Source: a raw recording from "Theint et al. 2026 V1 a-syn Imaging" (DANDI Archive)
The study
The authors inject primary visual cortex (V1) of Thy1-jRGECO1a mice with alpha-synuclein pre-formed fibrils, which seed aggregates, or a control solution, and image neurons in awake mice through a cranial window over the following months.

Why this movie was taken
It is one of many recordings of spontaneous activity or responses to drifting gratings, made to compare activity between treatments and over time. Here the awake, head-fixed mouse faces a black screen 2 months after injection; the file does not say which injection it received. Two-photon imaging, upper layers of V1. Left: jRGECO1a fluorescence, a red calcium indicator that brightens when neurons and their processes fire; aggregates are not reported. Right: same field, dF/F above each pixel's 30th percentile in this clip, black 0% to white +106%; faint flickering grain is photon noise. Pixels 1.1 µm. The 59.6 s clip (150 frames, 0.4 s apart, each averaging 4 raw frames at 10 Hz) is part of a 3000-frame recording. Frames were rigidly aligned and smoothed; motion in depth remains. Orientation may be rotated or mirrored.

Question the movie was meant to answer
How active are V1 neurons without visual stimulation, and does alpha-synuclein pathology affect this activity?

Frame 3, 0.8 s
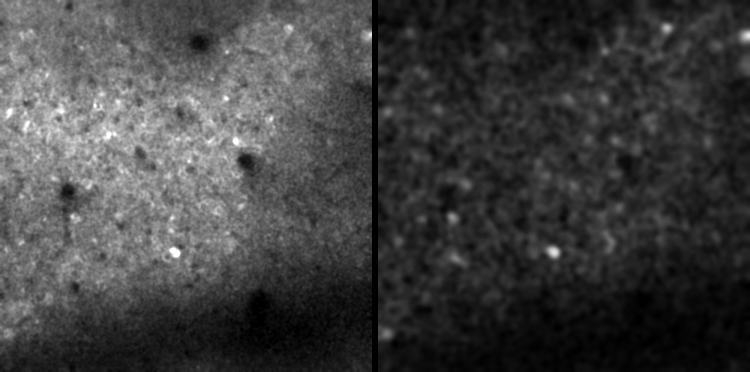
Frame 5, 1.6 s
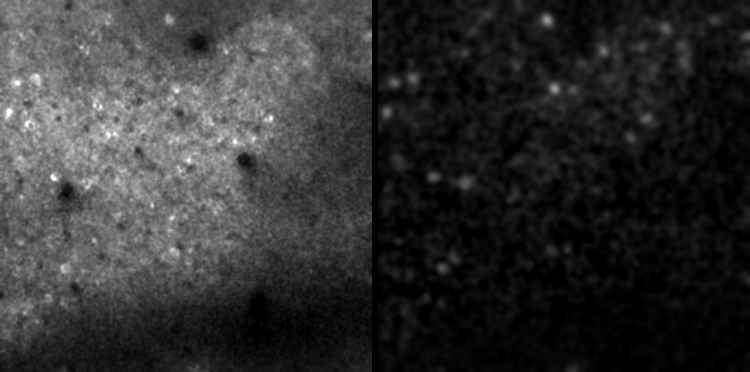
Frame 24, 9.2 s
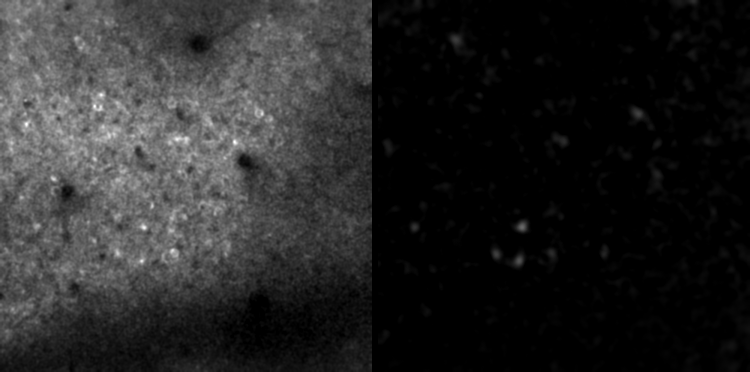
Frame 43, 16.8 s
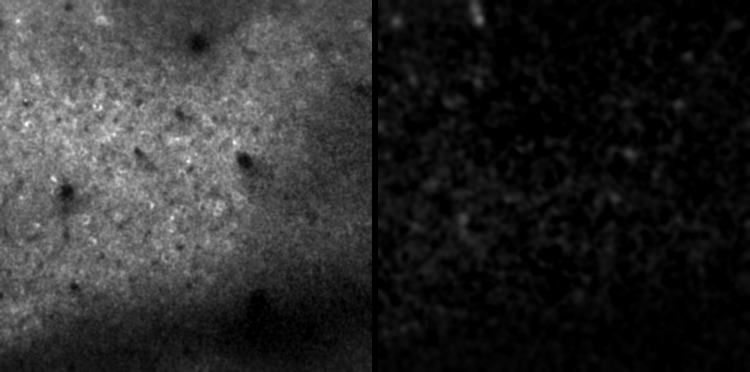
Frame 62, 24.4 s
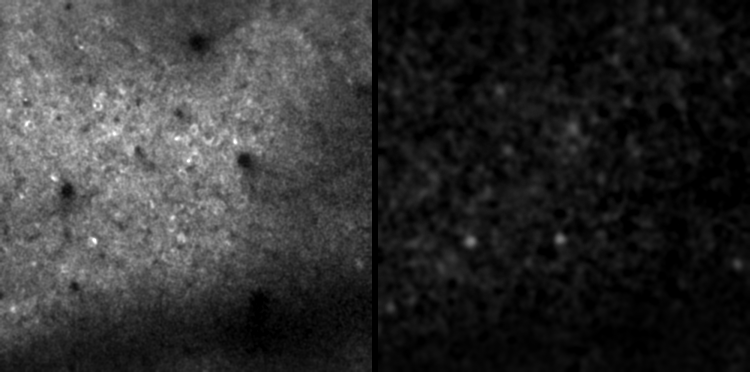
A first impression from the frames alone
One soma position lights up in most of the largest shared rises, across different focal planes. Frames: a soma at the same position, within a small fraction of a cell diameter, is the strongest or among the strongest at 0.8, 8.4, 13.6, 39.6-40.8 and 49.2 s. It is clearly raised at 50.8 s and weaker at 22.0, 27.6-28.0, 52.4 and 57.6 s. The notes treated the 0.8 s leader and the 'strongest soma' of 39.6 s as unrelated cells. Established: a minority of cortical neurons can be strongly coupled to population activity. Inference: this may be a strongly population-coupled neuron, visible through moderate depth shifts because a soma spans several micrometres. At 8.4 s it is bright one frame before the broad rise at 8.8 s. The alternative is two stacked cells at different depths.

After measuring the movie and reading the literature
One busy V1 neuron often joins shared brightening
One nerve cell in an awake mouse's visual cortex fires often and joined 8 of the 10 largest broad brightenings in a one-minute clip, an above-average but not exceptional tendency that weakened near the end and fits the known spread between neurons that follow the crowd and neurons that do not.

Some cortical neurons fire with their neighbours; others largely ignore them. The first reader proposed that one soma, bright in most large shared rises, is a strongly population-coupled neuron. The decisive tests, a z-stack and the full 10 Hz recording, could not be run.

The soma is real. It brightens at every listed time, at the same place within about one pixel in 11 of 11 events. Neighbouring cells do not explain it.

It joined 8 of the 10 largest whole-field brightenings, against 4.4 expected from time-shifted copies of its own trace. That is not significant after allowing for choosing the best of 194 positions (p 0.10), but 12 of 15 and 14 of 20 are (p 0.007). It missed those at 3.2, 36.8 and 44.4 s. It is the second-most active position, so many coincidences are expected. At the ten largest active-cell peaks it was present in 7, as three other cells were, and its rank ran from 4th to 188th. It was the brightest cell in 6 of 150 frames.

Its correlation with the active fraction of distant cells was 0.48, 9th of 95 (p 0.037 after selection). Against this, the value was 0.12 in frames 105-150, about average, and an alternative population measure placed it 24th to 44th. Coupling is thus above average in this clip, not exceptional or steady. Comparable cells were 9-13% of active cells in two other movies of this mouse and 0-1% in two movies of other mice; treatment and depth are unknown, so I do not interpret the difference.

The suggested lead over the population depends on neuropil correction: first of 95 with it, absent without it (asymmetry 0.01, p 0.46).

Processing matters. Averaging four frames to 0.4 s blurs timing. Clipping hides peak heights and may widen the spot. The clip is 600 of 3000 raw frames, so few shared rises were sampled. Whole-field brightness also moves vessel cores and shadow, so part of the shared rise is optical. None of these would create a compact soma signal at over twice its surroundings, but they could inflate its apparent sharing. The image changed modestly in frames 94-104 and the spot widened at 39.6-41.2 s with an unchanged centre; one soma at another depth, blur or a second soma all fit.

Cause is untested. A continuous range from soloists to choristers is known in awake mouse V1 (PMC6557841); nothing is left as new. The source paper could not be read.

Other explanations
1. Frequent firing plus selection by eye (about 25% as full explanation). For: second-most active; 4.4 of 10 hits expected by chance; top-10 hits p 0.10 after selection; late coupling absent. Against: best-of-95 coupling p 0.037 and top-15 and top-20 hits p 0.007; rate explains coupling weakly across cells (r 0.24).
2. Neuropil, brightness or focus artefact (about 15% as full explanation). For: whole-field brightness also moves vessel cores and shadow (r 0.59-0.68, relative slope 0.64-1.08), so part of the shared rise is scattered light, gain or motion; the cell correlates 0.52 with it, 2nd of 194. Against: a compact soma footprint at contrast above twice its ring, far beyond the 5.5% field SD; coupling remains after global subtraction (0.46, rank 12).
3. Two stacked cells (about 15%, can coexist with the above). For: half-radius 6.4 px at 39.6-40.0 s and 5.7 px at 40.4-41.2 s, against 5.0-5.3 px otherwise. Against: centroid unchanged. Blur, clipping or another depth of one soma would suffice. Z-stack needed.
4. Mixing with neighbours: ring cell (167,258) r 0.12, cell (183,238) r -0.31; rejected.
5. Behavioural state as common drive: compatible with the main explanation; no behaviour in the file.

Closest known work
Nearest opened: PMC6557841 (passages read): spontaneous two-photon imaging in awake mouse V1 L2/3; pyramidal cells span a broad continuous range from soloists to strongly coupled choristers, only a small fraction strongly correlated. Same: area, method, state, kind of finding. Differs: pairwise measure, GCaMP6s, no alpha-synuclein. Left as new: nothing beyond one more example.
PMC7224697 (passages read): population coupling in Allen Observatory mouse visual cortex calcium data, citing Okun et al. 2015 (not opened). Differs: links coupling to plasticity.
PMC8643497 (passages read): striatal fibril seeding raises spontaneous activity and whisking-associated synchrony in S1; pairwise correlation unchanged in stationary epochs. Differs: region, age, group-level result; injection of the present mouse unknown.
PMC5519560 (not opened; abstract opening): V1 neuropil modulations coherent across the cortical surface.
PMC13171287 (not opened; abstract opening): V1/V4 population coupling and cortical state in macaque.

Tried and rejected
Lead over population: present after ratio or global subtraction, absent in raw traces. Unique hub cell: rejected, 8 active cells more coupled. Neighbour mixing: rejected. Lateral drift: residual shift at most 0.4 px. Stacked-cell test by footprint: inconclusive because of clipping. Not possible: z-stack, full 3000 frames at 10 Hz, behaviour, treatment. Movie comparison is descriptive: treatment and depth unknown.

